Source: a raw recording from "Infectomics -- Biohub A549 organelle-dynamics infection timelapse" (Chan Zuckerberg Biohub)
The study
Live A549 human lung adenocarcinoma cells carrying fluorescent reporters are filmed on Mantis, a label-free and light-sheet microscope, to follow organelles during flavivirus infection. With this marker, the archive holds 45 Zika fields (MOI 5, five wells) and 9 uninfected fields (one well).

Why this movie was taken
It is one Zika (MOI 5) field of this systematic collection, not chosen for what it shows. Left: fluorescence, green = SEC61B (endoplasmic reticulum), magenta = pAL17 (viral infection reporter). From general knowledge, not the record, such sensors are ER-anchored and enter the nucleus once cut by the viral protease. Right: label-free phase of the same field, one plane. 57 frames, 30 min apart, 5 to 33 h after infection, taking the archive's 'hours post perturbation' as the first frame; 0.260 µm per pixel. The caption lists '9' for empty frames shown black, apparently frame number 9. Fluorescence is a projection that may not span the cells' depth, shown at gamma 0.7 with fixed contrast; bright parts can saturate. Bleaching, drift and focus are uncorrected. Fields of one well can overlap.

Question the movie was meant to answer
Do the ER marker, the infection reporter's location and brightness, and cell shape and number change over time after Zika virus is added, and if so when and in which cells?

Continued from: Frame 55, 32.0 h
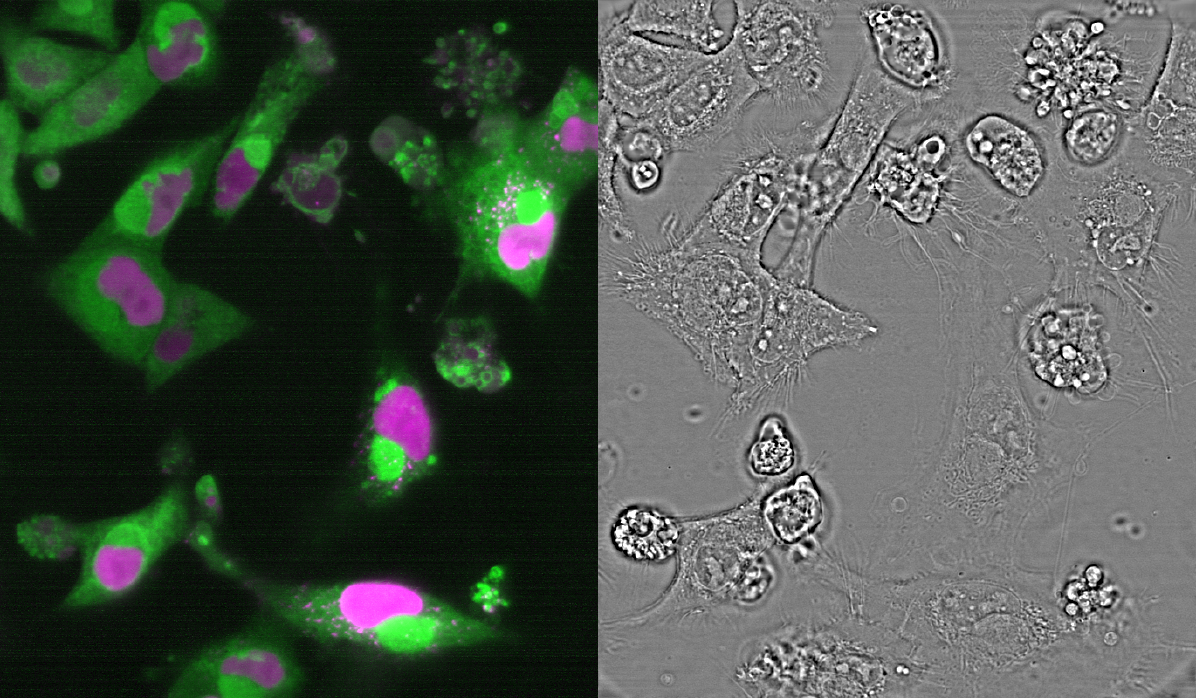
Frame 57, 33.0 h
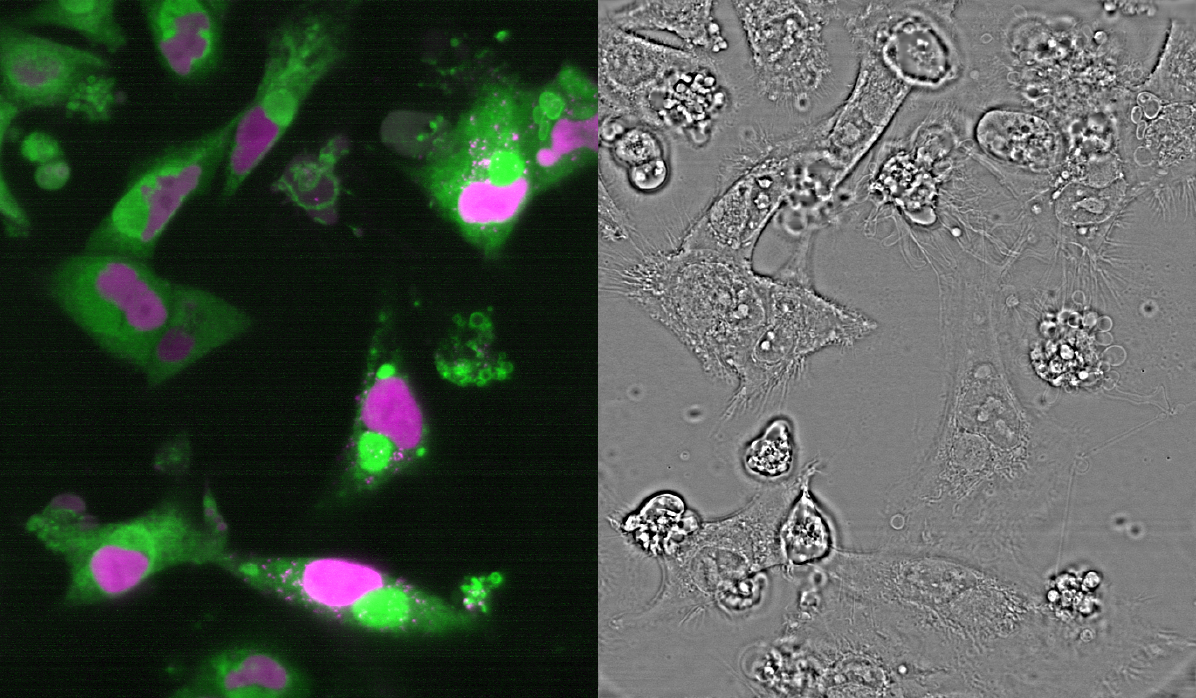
Death finally reaches the pale daughters, while all three brightest candidates end the movie alive. The slender, reporter-poor pale cell at the upper left is still spread at 32.5 h, but by 33.0 h a cluster of blebs with small SEC61B vesicles replaces it, as in apoptosis. Its weak nuclear reporter could mean low sensor expression, or death by stress without much protease activity.

In the cell that migrated in, the nucleus swings around its persistent ER ball and its notch smooths, so the two move as a mechanically coupled unit. In the lower candidate, a loose ER patch at the opposite nuclear pole rounds into a second compact body while the cell narrows. The right-edge nucleus gains a round, reporter-filled bulge, resembling the lower candidate's earlier reversible one.

By the end, compact ER beside a reporter-filled nucleus has appeared in a subset, in some from well before 23 h. In uninfected fields filmed the same way, nuclear reporter fades instead, no such ER balls are evident, deaths are isolated and the cells keep filling the field. The pattern therefore probably marks infection, although it predicts the timing of death poorly.

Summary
Zika uses the ER to make and cut its polyprotein and to build replication sites, so these A549 cells report ER shape (SEC61B) and, probably, viral protease activity (pAL17 entering the nucleus). At 5 h the cells were spread or dividing, with reporter in cytoplasm, puncta and some nuclei, as in uninfected fields. Reporter built up in a subset of nuclei from about 8.5 to 12.5 h and in initially dark ones from about 17 to 23 h, as cytoplasmic reporter fell by about 85 percent. A related ER-anchored sensor begins moving at about 8 h in dengue infection (PMC9640912). Divisions continued until at least 22 h. Dense ER dented a reporter-filled nucleus by 14 h and condensed into persistent balls in several cells by 25 h, resembling the perinuclear replication compartments described for Zika (PMC10754076). Apoptosis-like deaths began at 15 h, recurred from 22 h and peaked with seven between 27.5 and 30 h. By 33 h about 16 cells had died, while the brightest remained.

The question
Largely answered for the field, less so for single cells. Cells with nuclear reporter above a fixed level rose from about half of the detected nuclei at 5 h to nearly all by 22 h, apart from a pale, sensor-poor group. Other Zika fields show the same rise; in three uninfected fields such nuclei became rare, cytoplasmic reporter fell much less, compact ER balls were not evident, deaths were isolated and cell-covered area grew to about two to three times its start. Here it fell by a third. The changes therefore probably reflect Zika. Their order varies: the ER-bright cluster cell gained reporter, then a dented nucleus, then died; the gap-side cell was dented first, gained reporter from 19.5 h, formed a ball by 25 h and died at 31 h; the horseshoe cell, visible only later, brightened and died at 29 h. The uninfected fields all come from one well, and no viral antigen was imaged. The 19.0 h fluorescence is unusable.

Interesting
1. The ER ball and nucleus turn together, and nuclear bulges appear and resolve without visible reporter loss (26.5 to 33 h), but the ER-bright cluster cell lost three quarters of its nuclear reporter to dilution in the cytoplasm by 21 h and died at 22 h. Its nuclear barrier or import probably failed. I am sure of the loss, unsure of the cause. Other work disagrees on whether microtubules gather the ER (PMC10754076, PMC13288479). Image lamin, nucleoporins, vimentin and a protease-independent nuclear marker, and try dynein inhibition.

2. Mitosis separates sensor states: most daughters refill their nuclei within about half an hour, but one lineage stayed dark, then tripled its nuclear reporter between 15.5 and 23 h. Darkness there probably meant little cleavage yet, not a missing sensor, whereas the pale lineage never gained. Confidence is moderate. Test with a cleavage-resistant sensor, protease inhibitor and lineage tracking.

3. Reporter brightness and death are poorly coupled: dim cells died while the brightest, most ER-compacted ones survived. Zika delays apoptosis (PMC6912272), and one-sided ER clustering is reported to postpone death in A549 cells (PMC13288479), so compaction may be protective; alternatively dim cells have weak sensors or are bystanders. The pattern is clear, but the sample is small. Combine a caspase reporter with end-point viral RNA staining, with and without interferon blockade, against uninfected fields.

